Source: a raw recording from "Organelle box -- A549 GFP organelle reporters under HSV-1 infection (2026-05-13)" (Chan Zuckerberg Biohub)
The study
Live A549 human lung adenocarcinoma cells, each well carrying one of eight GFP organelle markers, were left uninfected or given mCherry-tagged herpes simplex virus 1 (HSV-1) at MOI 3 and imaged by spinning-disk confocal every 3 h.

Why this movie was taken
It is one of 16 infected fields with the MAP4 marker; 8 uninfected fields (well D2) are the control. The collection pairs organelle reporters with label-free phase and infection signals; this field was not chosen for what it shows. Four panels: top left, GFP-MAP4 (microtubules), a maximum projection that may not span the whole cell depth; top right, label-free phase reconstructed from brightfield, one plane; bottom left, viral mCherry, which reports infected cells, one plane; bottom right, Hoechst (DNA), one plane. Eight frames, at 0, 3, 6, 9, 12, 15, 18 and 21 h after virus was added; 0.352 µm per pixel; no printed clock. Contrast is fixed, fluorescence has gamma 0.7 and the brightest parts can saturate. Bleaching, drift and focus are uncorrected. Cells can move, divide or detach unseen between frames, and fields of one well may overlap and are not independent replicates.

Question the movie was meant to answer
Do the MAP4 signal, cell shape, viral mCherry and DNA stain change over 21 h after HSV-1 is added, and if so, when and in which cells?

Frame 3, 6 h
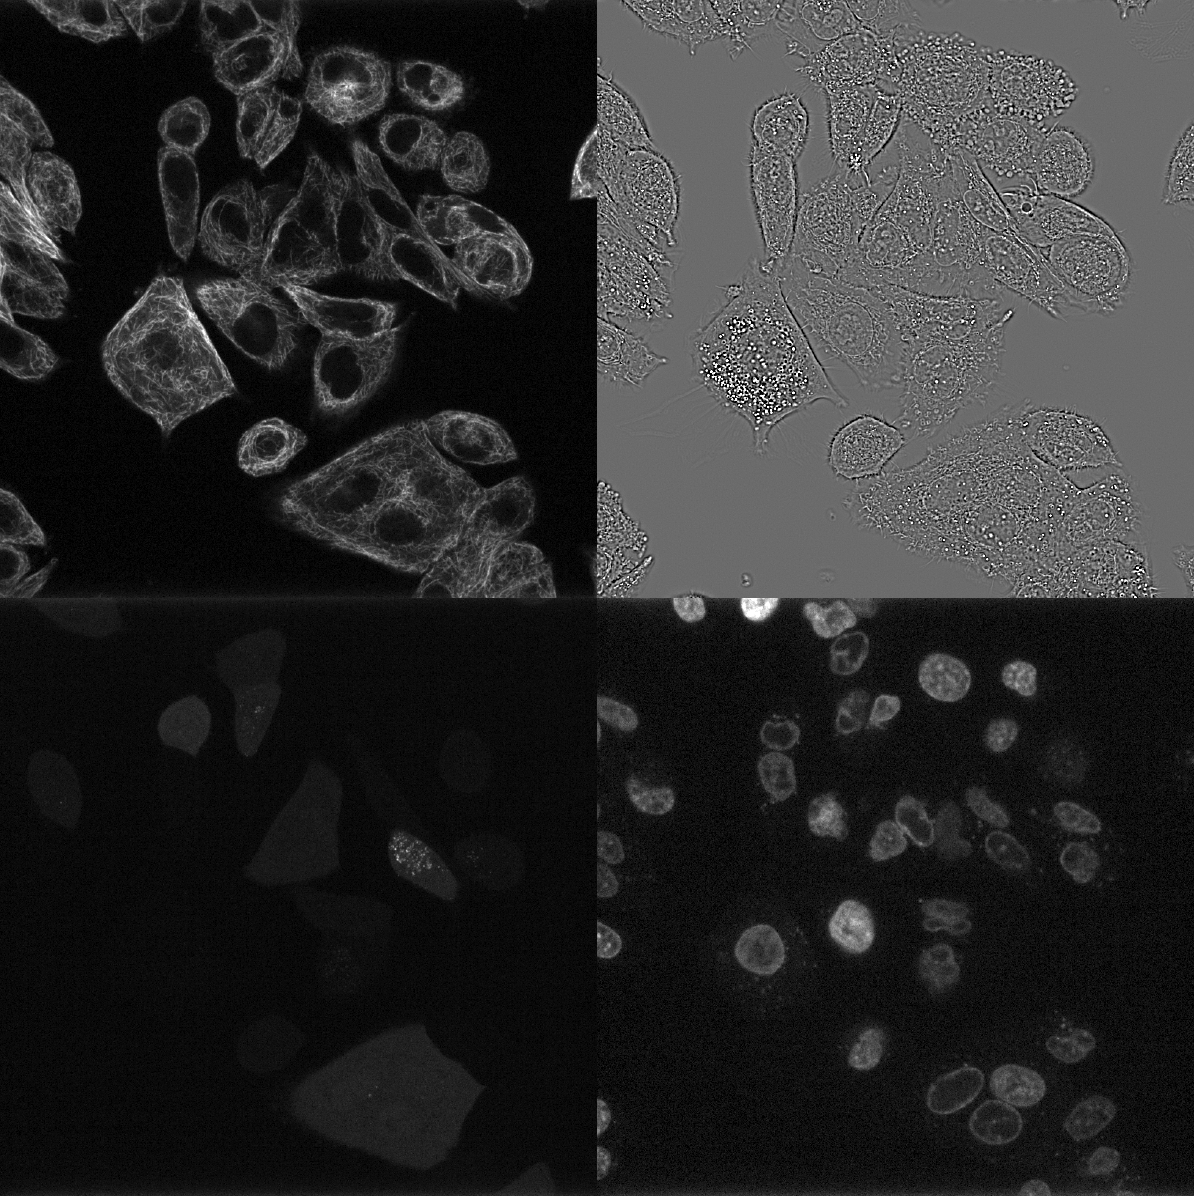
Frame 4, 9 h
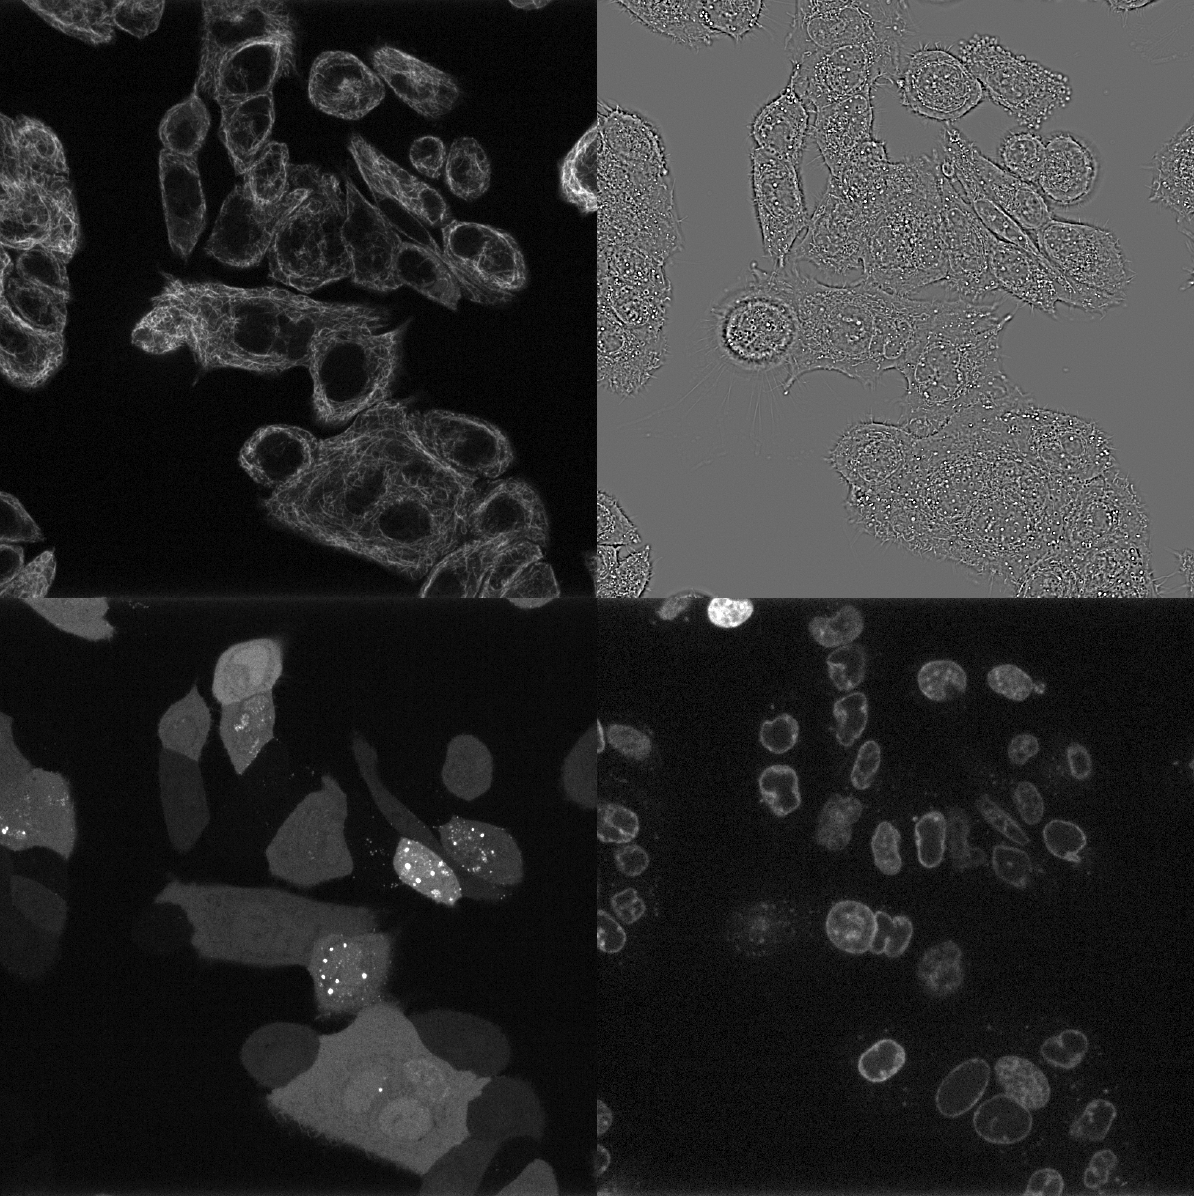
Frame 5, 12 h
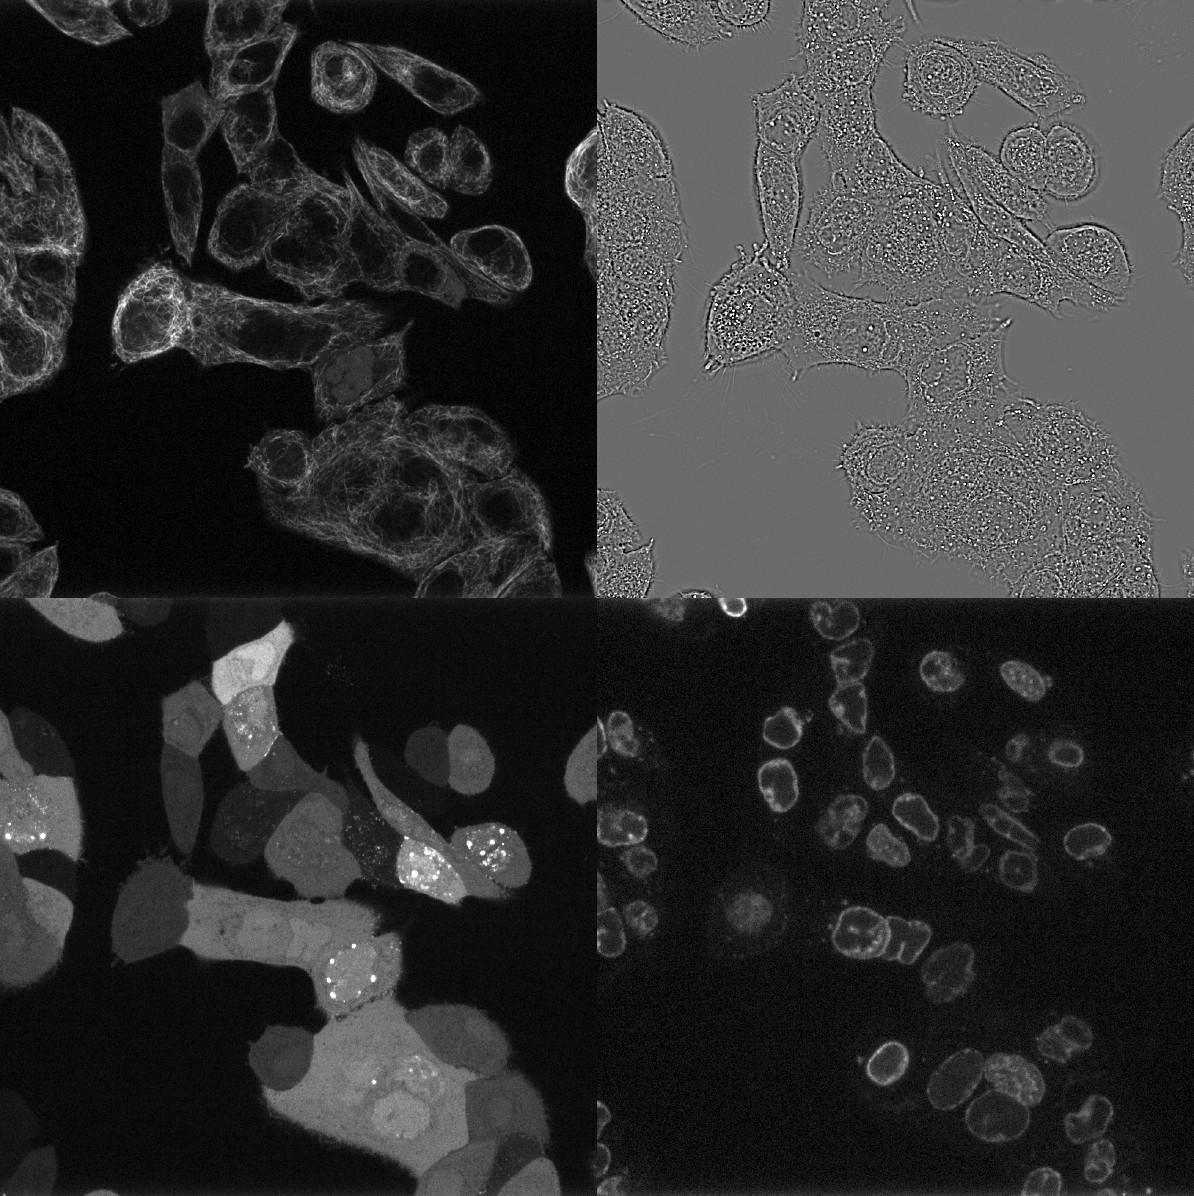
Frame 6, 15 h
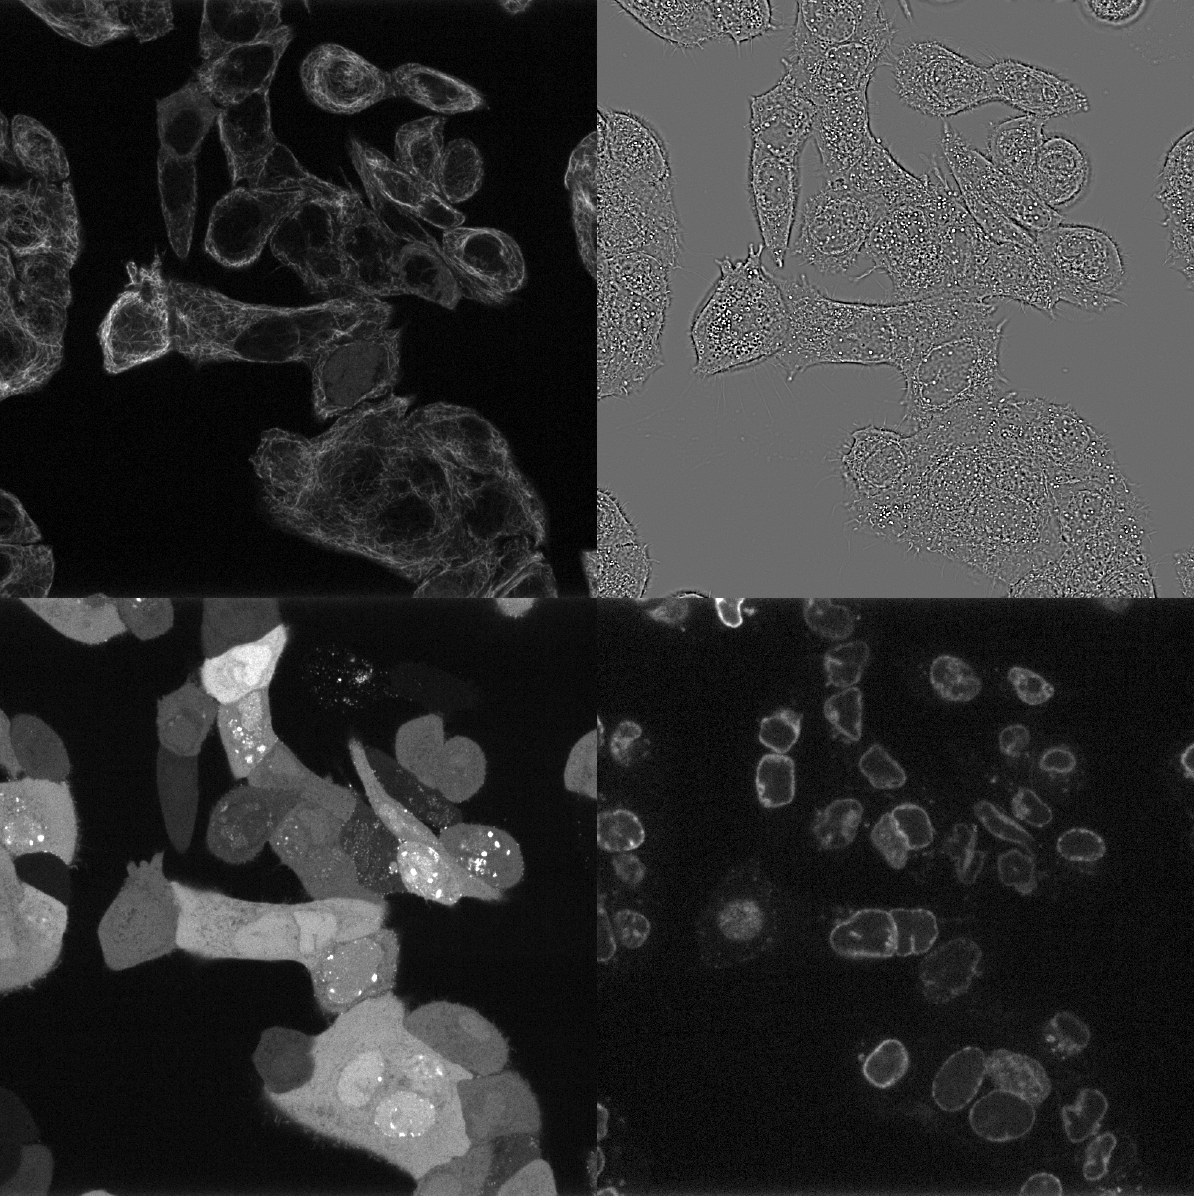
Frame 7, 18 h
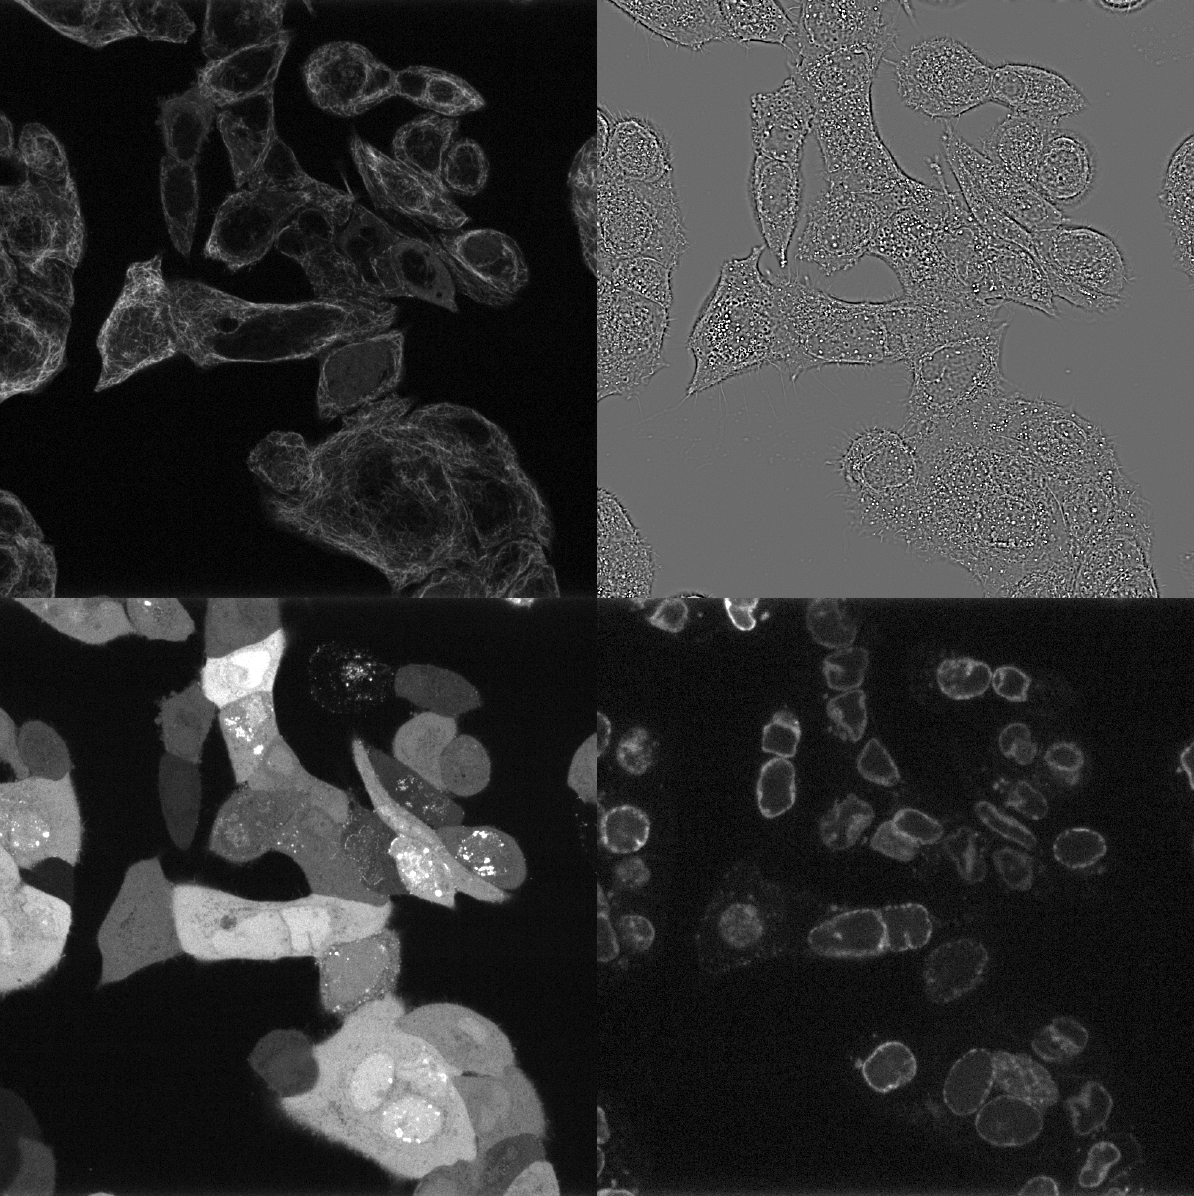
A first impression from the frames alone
Nuclei sharing one cytoplasm keep different chromatin states for about 15 h. Two nuclei are hollow with DNA-rich rims from 6 h, while the third stays textured through 21 h although all three have similar mCherry enrichment. Diffusible viral proteins should reach every nucleus, so chromatin displacement seems to depend on something local to each nucleus, probably whether a viral genome entered it before fusion. If so, fusion does not quickly convert the added nucleus, and nuclear mCherry does not report replication.

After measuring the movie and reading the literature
Fused infected cells can keep unlike nuclei
In three of eight fused, herpes-infected lung cells that I examined, one nucleus kept ordinary-looking DNA for six to fifteen hours beside a nucleus whose DNA had been pushed to its rim, although both held similar amounts of the viral reporter protein; in three others the lagging nucleus changed within hours.

What is untested comes first: no viral DNA label, no Hoechst z-stack and only one infected well, so the cause is open.

During HSV-1 infection growing replication compartments push host DNA to the nuclear edge, and a Hoechst-stained nucleus becomes a hollow ring (established; PMC6832731). The first reader saw two hollow nuclei and one textured nucleus in one fused cell.

That holds. From 6 h the three nuclei share one mCherry and MAP4 outline, with similar cytoplasmic mCherry all round to 15 h. Rim/core Hoechst is 1.7-2.4 in two nuclei and 0.75-0.88 in the third through 21 h, and all three concentrate mCherry. The two hollow nuclei already had higher rim ratios at 3 h, before visible fusion with the third cell. The textured nucleus is as sharp as the others until 18 h. No uninfected nucleus-frame of 464 reached 1.2.

I examined eight syncytia in four infected fields, not an exhaustive count. Discordance lasted in three: this one, another in the same movie (2.4-3.2 against 0.90-1.26 from 6 to 21 h), and one in C_2_11 (9-15 h, then partly resolving). In three others the textured nucleus became hollow about 3-9 h after joining. In one all were rimmed by 12 h, and in one neither nucleus became clearly hollow. So fusion sometimes leaves a nucleus unconverted, but the reader's general statement is contradicted as often as it is met. At MOI 3 the converting nuclei may have carried their own genomes.

My best explanation is that remodelling is decided nucleus by nucleus (0.6). The textured nucleus may lack an active genome, as the reader proposed, or hold small compartments; the mCherry pattern does not separate these. Host state may matter: textured nuclei were brighter in Hoechst, yet an equally bright one converted.

Could the imaging have made it? MAP4 is a projection, so filaments over a nucleus do not give its height. Hoechst and mCherry are single planes, so a grazing section or overlapping cells remain possible (0.15 and 0.1). Gamma was undone, and comparing nuclei within one frame guards against bleaching. Three-hour gaps leave the fusion time uncertain.

That nuclear mCherry does not report chromatin displacement is seen in these three cells, and over 37 infected nuclei the two did not correlate. That it does not report replication is inferred. No paper accompanies the record, and I found no report following unlike nuclei in one HSV-1 syncytium.

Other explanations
1. The textured nucleus is a grazing or different-height section of a hollow one; 0.15. For: one Hoechst plane; MAP4 filaments cross B (core MAP4 27 against 8 in A and C at 6 h); the second pair overlaps at 15-21 h. Against: B's edge is as sharp as A's and C's to 18 h; the second pair is well apart and crisp at 9 h. Edge width was not measured for cases 2 and 3.
2. Overlapping separate cells; 0.1. For: a border touches B at 18-21 h, and in case 2 neighbouring mCherry regions press together from 15 h. Against: single mCherry outlines at 6-15 h (B), 6-12 h (case 2) and 9-15 h (case 3).
3. Host state of the nucleus (cell cycle, ploidy, dense chromatin); 0.15 as the sole cause. For: textured nuclei were brighter in Hoechst: B 95 against 24 and 19 at 3 h; case 3, 53 against 21 at 6 h; case 2, 40 against 28 at 6 h. Against brightness alone: an equally bright added nucleus (87 at 6 h) became hollow.
4. Ordinary infected-cell variation rather than anything about fusion; compatible with the main explanation. By the looser automatic measure 13 of 37 mCherry-positive nuclei at 15 h read below 0.95 and 14 above 1.2, and ratio did not correlate with mCherry (Spearman 0.15, p 0.36).
5. Misassigned nuclei between 0, 3 and 6 h: affects only the pre-fusion claim.

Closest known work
Nearest: PMC6832731 (opened at passages). Same: growing HSV-1 compartments displace chromatin to the rim between 6 and 11.5 h. Differs: single nuclei; a search for syncytia terms inside it returned none. Left as new: unlike chromatin states of nuclei in one HSV-1 syncytium followed over time.
PMC6546242 (review, passages from offset 8800 read): compartments within one nucleus differ and genomes there have different fates; nothing on several nuclei in one cytoplasm in what I read.
PMC6570482 (passages): abortive and productive infection side by side, cell-cycle effect; unit is the cell.
PMC10675736 (passages): HSV-1 syncytia with Hoechst; the passages count nuclei and do not score chromatin.
PMC13757682 (review, passages) and PMC7948757 (passages): chromatin marginalisation and a stage reporter; no comparison of nuclei in a syncytium in passages read.
PMC5378911, PMC5473834, PMC5138200, PMC9431706: titles and openings only.

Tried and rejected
My first draft said B was the only exception; a full-field check at 15 h and zooms found two more lasting cases and one syncytium with no clearly hollow nucleus, so that was withdrawn. Focus as the cause for B: edge widths match to 18 h. Hidden membrane round B: none in mCherry sectors to 15 h. Hoechst brightness as sufficient cause: rejected. mCherry/Hoechst anticorrelation as proof of small compartments: not specific. Fitted outlines are displaced in some frames of checks, so those ratios are approximate; the images were checked by eye. The automatic measure merges touching nuclei and missed A, B and C, so it is not used to rank B. First edge script gave no numbers, replaced in a check. Literature searches on HSV-1 syncytia, heterokaryons and cytomegalovirus syncytia gave no match.

